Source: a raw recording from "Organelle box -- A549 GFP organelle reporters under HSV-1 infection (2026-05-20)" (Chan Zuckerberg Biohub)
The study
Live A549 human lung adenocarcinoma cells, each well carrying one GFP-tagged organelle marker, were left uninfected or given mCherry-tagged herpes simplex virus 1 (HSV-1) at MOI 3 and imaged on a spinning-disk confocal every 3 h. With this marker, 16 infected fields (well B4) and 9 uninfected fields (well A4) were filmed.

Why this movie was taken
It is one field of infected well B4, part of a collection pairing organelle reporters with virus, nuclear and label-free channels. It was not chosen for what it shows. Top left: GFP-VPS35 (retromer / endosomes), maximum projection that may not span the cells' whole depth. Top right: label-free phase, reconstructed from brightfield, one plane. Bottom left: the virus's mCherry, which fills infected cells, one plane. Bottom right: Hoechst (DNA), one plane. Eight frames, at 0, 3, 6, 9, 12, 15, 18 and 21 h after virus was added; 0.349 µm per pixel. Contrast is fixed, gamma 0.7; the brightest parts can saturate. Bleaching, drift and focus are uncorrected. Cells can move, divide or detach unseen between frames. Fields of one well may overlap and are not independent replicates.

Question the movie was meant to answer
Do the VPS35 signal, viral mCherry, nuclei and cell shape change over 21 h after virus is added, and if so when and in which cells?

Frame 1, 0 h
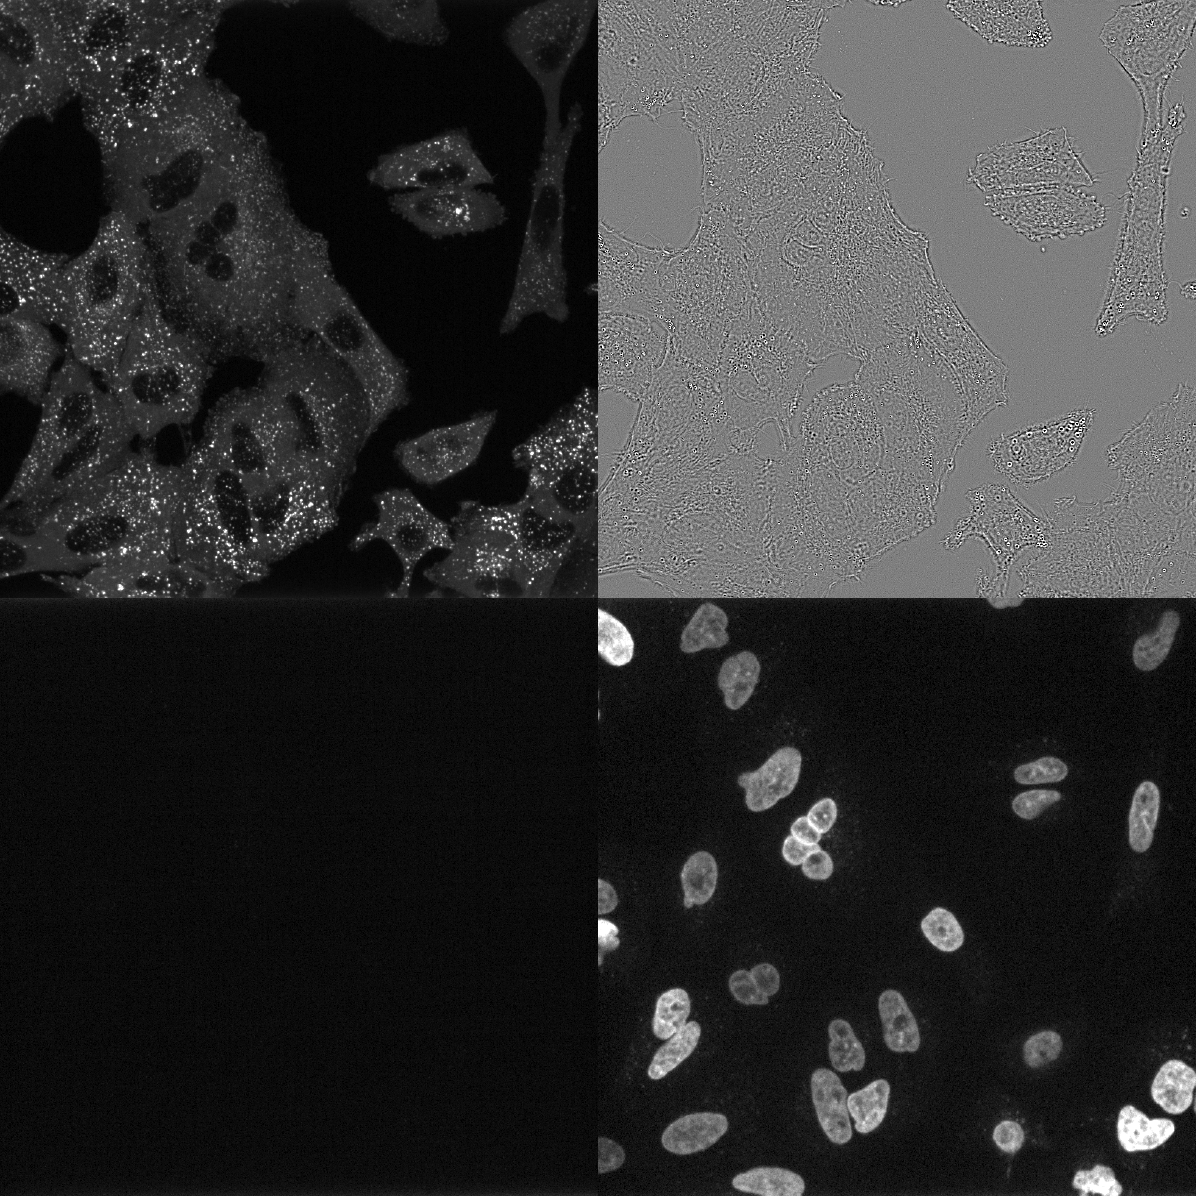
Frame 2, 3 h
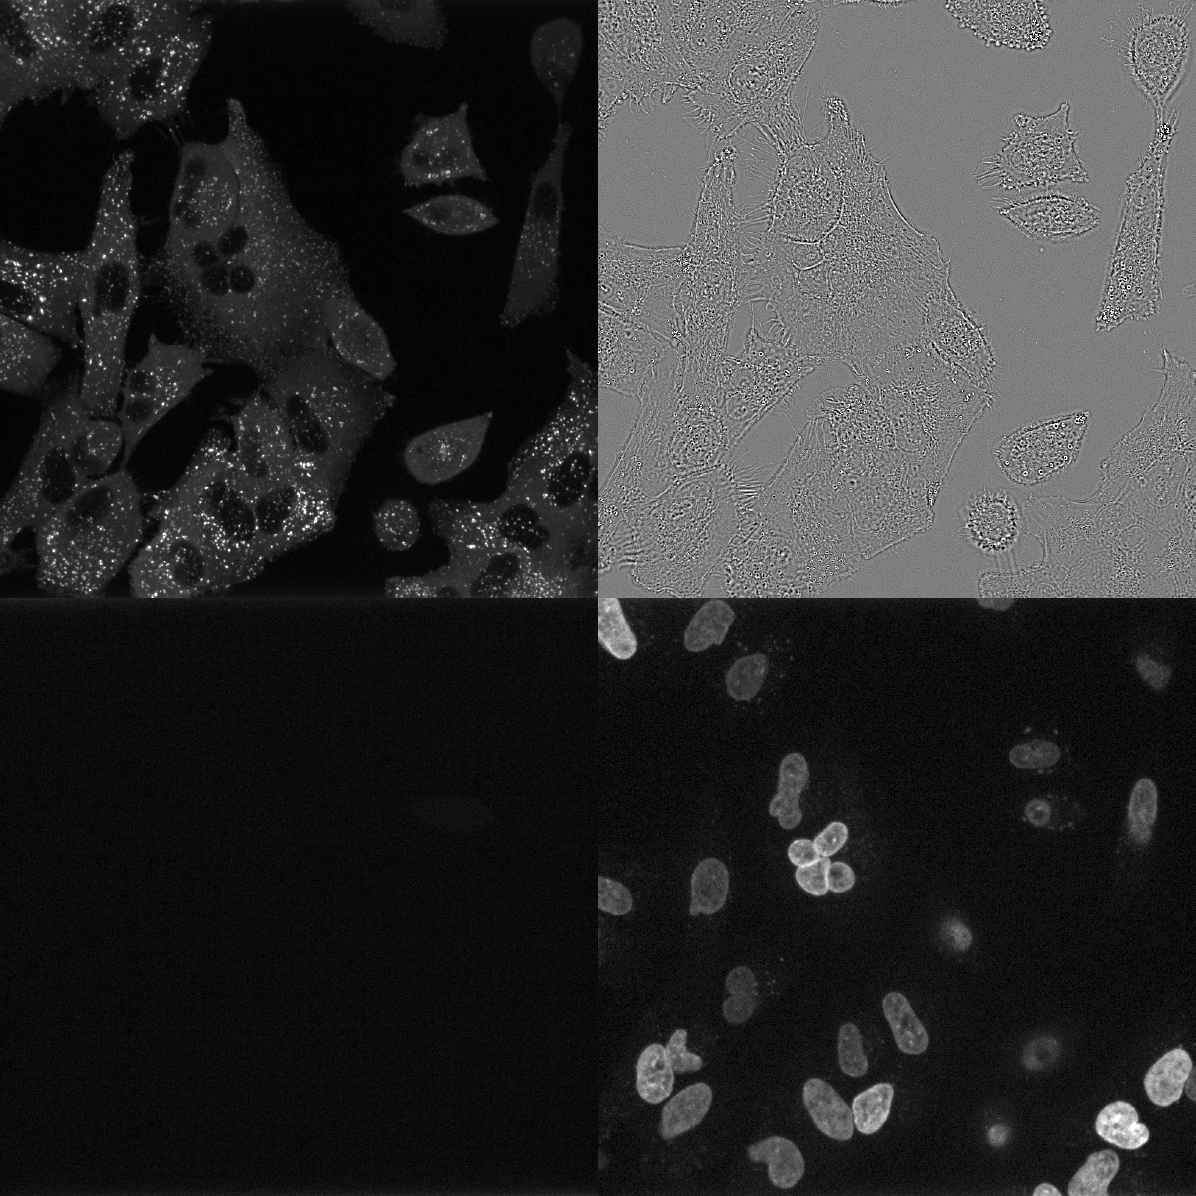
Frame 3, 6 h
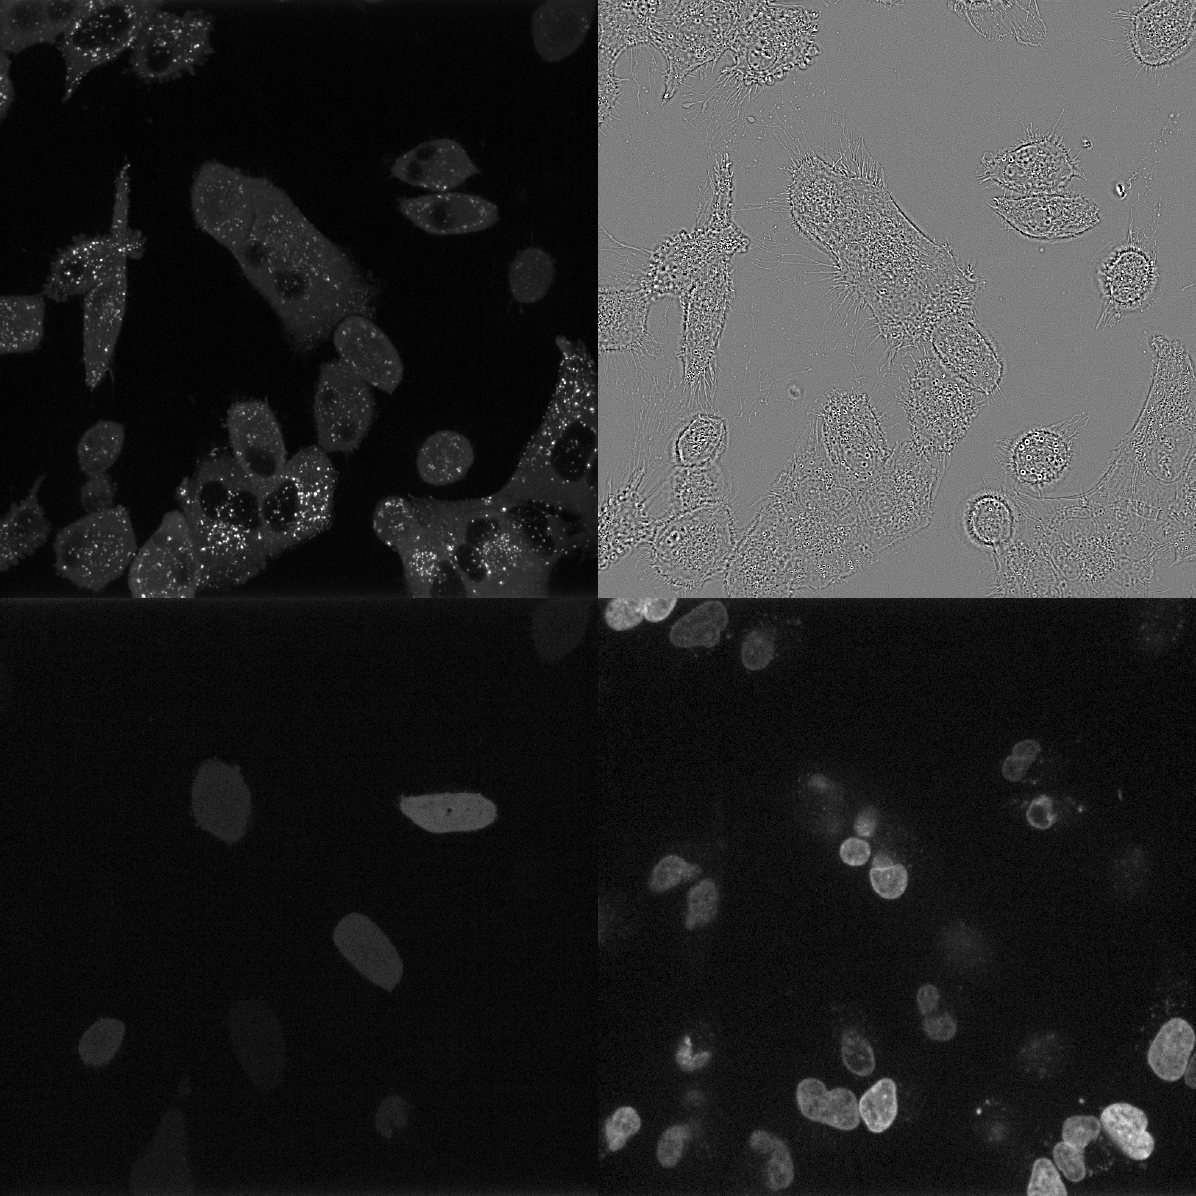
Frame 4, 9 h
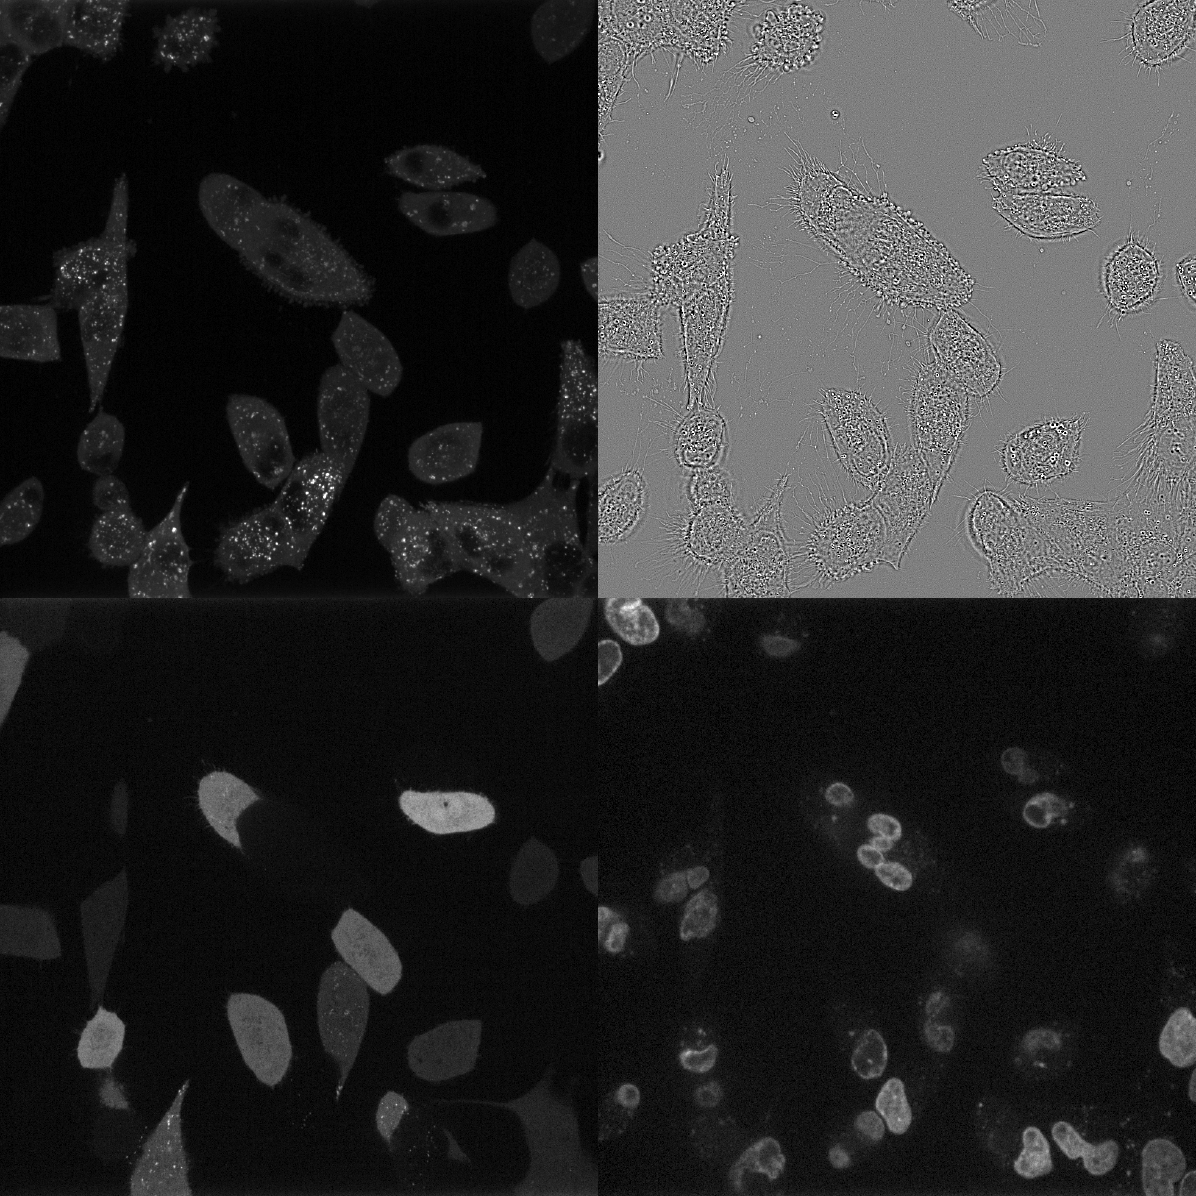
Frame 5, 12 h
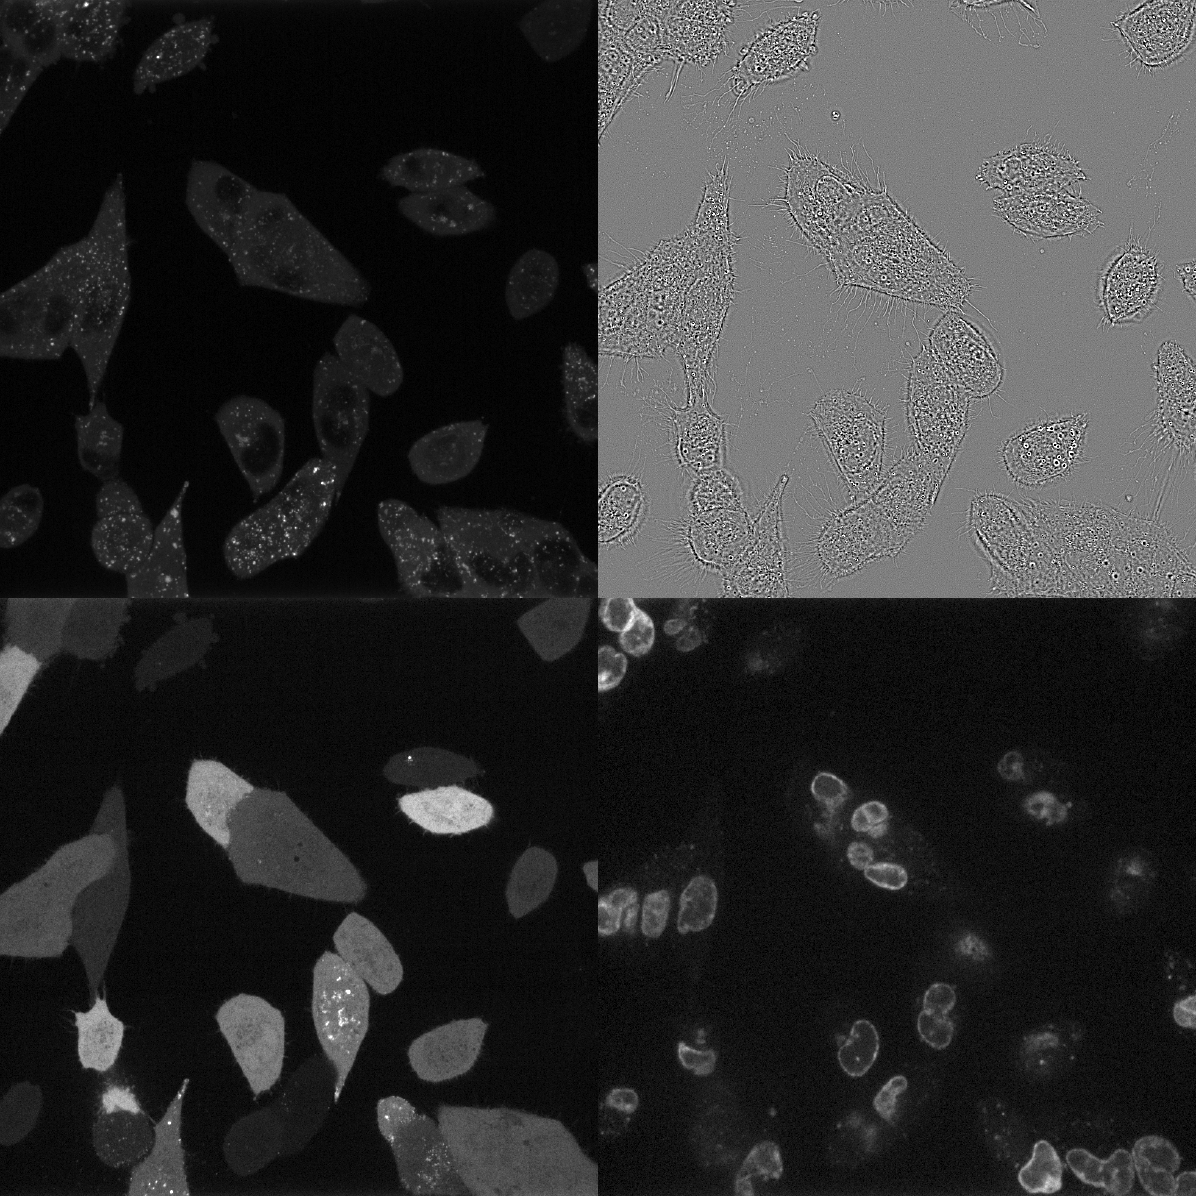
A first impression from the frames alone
Cells contract within 3 h, before the viral reporter is detectable, and some later re-spread while reporter rises. Seen: by 3 h the sheet pulls in and leaves strands, while only one cell has faint mCherry. Cover falls until 9 h, then holds. The multinucleate cell is compact at 9 h and spreads again by 15 h as its mCherry climbs. Earlier comparison: uninfected fields gain cover. Established: HSV-1 entry signals to the cytoskeleton, and immediate-early or tegument proteins act before a reporter matures. Inference: an early, partly reversible adhesion response is separate from late cytopathic rounding. Inoculum composition or a medium change could also cause it.

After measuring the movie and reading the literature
Herpes-infected cells shrink before glowing; some flatten again
In the four filmed fields given herpes simplex virus, lung cancer cells pulled in mostly 3 to 6 hours after virus was added, often before the virus's red marker was visible, and a few of them flattened out again as the red signal climbed; whether the virus itself causes this was not tested.

The decisive test, virus-free inoculum, is missing, and there is one well per condition; cause is therefore untested. What is seen is as follows.

In 4 of 4 infected fields, A549 cells lose about half their footprint by about 9-12 h, and 2 of 2 uninfected fields gain cover. In the main field, cover falls from 65.5 % to 58.5 % at 3 h, 38.5 % at 6 h and 33.6 % at 9 h. At 3 h only one cell is faintly red, and at 6 h less than a fifth of cell area is red. Phase shows retraction fibres and blebs on the shrunken multinucleate cell, so its change is one of shape and not of GFP brightness or projection.

In 3 of 4 hand outlines, 32-47 % of area goes between 3 and 6 h while mean mCherry is no more than 0.3 grey; in the fourth, the measured loss and the red signal arrive in the same interval. The two outlines measurable at 0 h had not shrunk by 3 h, so the first reader's 'within 3 h' is only the onset for the field.

Is each cell on its own clock? The multinucleate cell contracts and reddens later than its neighbour. Places around cells red at 6 h had lost more cover by 3 h than red-negative places (0.87, n=19, v 0.97, n=24; p=0.011, not independent). By 6 h the two are nearly equal (0.77 v 0.80), which a shared or neighbour-driven stimulus would also give. Edge roughness is greater in red-poor than in red-rich edges, but mid-red edges stay rough late, uninfected edges roughen too, and two of three re-spreading outlines do not follow the pattern. Cell autonomy is thus favoured weakly.

Re-spreading is real but selected: 3 of 4 outlines. The multinucleate cell grows from 1136 to 2168 µm2 between 9 and 15 h while mCherry rises from 4 to 111, without absorbing its neighbour. Field-wide GFP cover recovers by only 1-3 points; many cells stay compact.

'Before the reporter' is not 'before viral genes': promoter timing, maturation, one-plane imaging and the black point could account for the lead. Actomyosin or adhesion signalling is untested.

No paper accompanies the data. The nearest opened work is vaccinia contraction, blebbing and respreading through F11 and ROCK (PMC5425256). For HSV-1, rounding and blebbing are described later, and one study reports no volume oscillation. What is left as new is an early contraction with partial re-spreading in HSV-1 wells of A549, not found in a limited search: a new case of a known kind that needs a mock-controlled, faster movie.

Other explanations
1. Inoculum, medium change, temperature or well. ~0.25. For: one well each, no mock, red-negative places also contract by 6 h (0.80 v 0.77). Against: loss is largest at 3-6 h, not at once, and cells contract at different times.
2. Paracrine signal, or mechanical release as neighbours retract. ~0.15 as main cause. For: sheets pull apart together. Against: cells inside sheets contract while neighbours remain spread. Not excluded.
3. The lead over mCherry is only reporter lag in an ordinary early cytopathic effect; overlaps the best explanation. ~0.6 that the lead is mainly this. It does not explain re-spreading.
4. Fusion or merged outlines explain re-spreading. ~0.1 for the multinucleate cell: GFP and mCherry boundaries persist to 21 h. Possible for large cells at the left margin and in B4_0; within the B4_13 pair and the B4_15 trio, fusion among the outlined cells was not excluded, though it would not by itself add area.
5. Detachment or movement out of field explains part of the cover loss. Not counted; it cannot explain the shrinkage of followed cells.
6. Imaging artefact, including projection. <0.05. See tried_and_rejected.

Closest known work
Nearest opened: PMC5425256 (passages read): vaccinia, HeLa and U-2 OS; F11/RhoC-ROCK contraction and blebbing in the first hours, maximal about 3 h 40 min, then respreading as F11 falls. Same: contraction, blebbing and respreading of infected cells, cell area plotted. Differs: a poxvirus with F11. Left as new: the same sequence, slower and asynchronous, in HSV-1 wells of A549, relative to a late-appearing reporter; 3 outlines of re-spreading.
PMC6249643 (passages read): holo-tomography; vaccinia cells shrink and recover in cycles; the abstract says HSV did not induce volume oscillations. HSV-1-GFP (CMV promoter, MOI 10) in HeLa: CPE from 8-10 h, roughening at 16 h; images at 0 h and then 8 h or later. Partly contrary, but volume is not spread area and 0-8 h was not sampled there.
PMC7948757 (passages read): dual-reporter HSV-1, MOI 3; rounding in stages 3-4, with gC-mCherry, blebbing and thin protrusions in stage 4. Same: rounding and blebbing by HSV-1. Differs: late; no re-spreading in the passages read.
PMC5676043 (passages read): single-cell HSV-1 reporter tracking with shape and motility features; no contraction/re-spread cycle in the passages read.
PMC5671993 (not opened, abstract): HSV-1 gene-expression onset varies by more than 3 h between cells, fitting the asynchrony.
PMC10385634 (not opened, abstract): ICP4-associated Rap1b activation early in HSV-1 infection.
PMC8500954 (not opened, abstract): cytoskeletal change after HSV-1 in trabecular meshwork cells.

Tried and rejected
Fusion with the neighbour as the source of the multinucleate cell's regained area: rejected, boundary persists and neighbour's area is flat.
Projection, averaging, excerpting: the GFP maximum projection gives the widest outline within its depth; one that missed a cell's basal layer could understate a thin cell, but the single-plane phase shows the same shrinkage and re-spreading for the multinucleate cell (other cells' phase was not examined closely). mCherry is one plane with a black point, so faint or out-of-plane signal at 3-6 h could be missed; hence 'before detectable' only. Field cover averages contraction with detachment and movement. 3 h frames cannot order events within an interval.
Threshold or GFP dimming: dimming would shrink outlines, not enlarge them; three thresholds agree.
Hidden mCherry at 3 h: pooled cell-minus-background 0.09 grey in the main field; -0.09, 0.24 and 0.44 in B4_15, B4_13, B4_0, where a few faint cells are visible in B4_15 and B4_0.
Edge fringe as a specific bleb measure: rejected, it rises in uninfected fields and does not track contraction in 2 of 3 re-spreading outlines.
The 0 h outline of the multinucleate cell was too confluent to draw. The first reader's 'long cell at the right margin' was checked by eye only: a bicellular strip at 0-3 h, small separate ovals from 6 h.

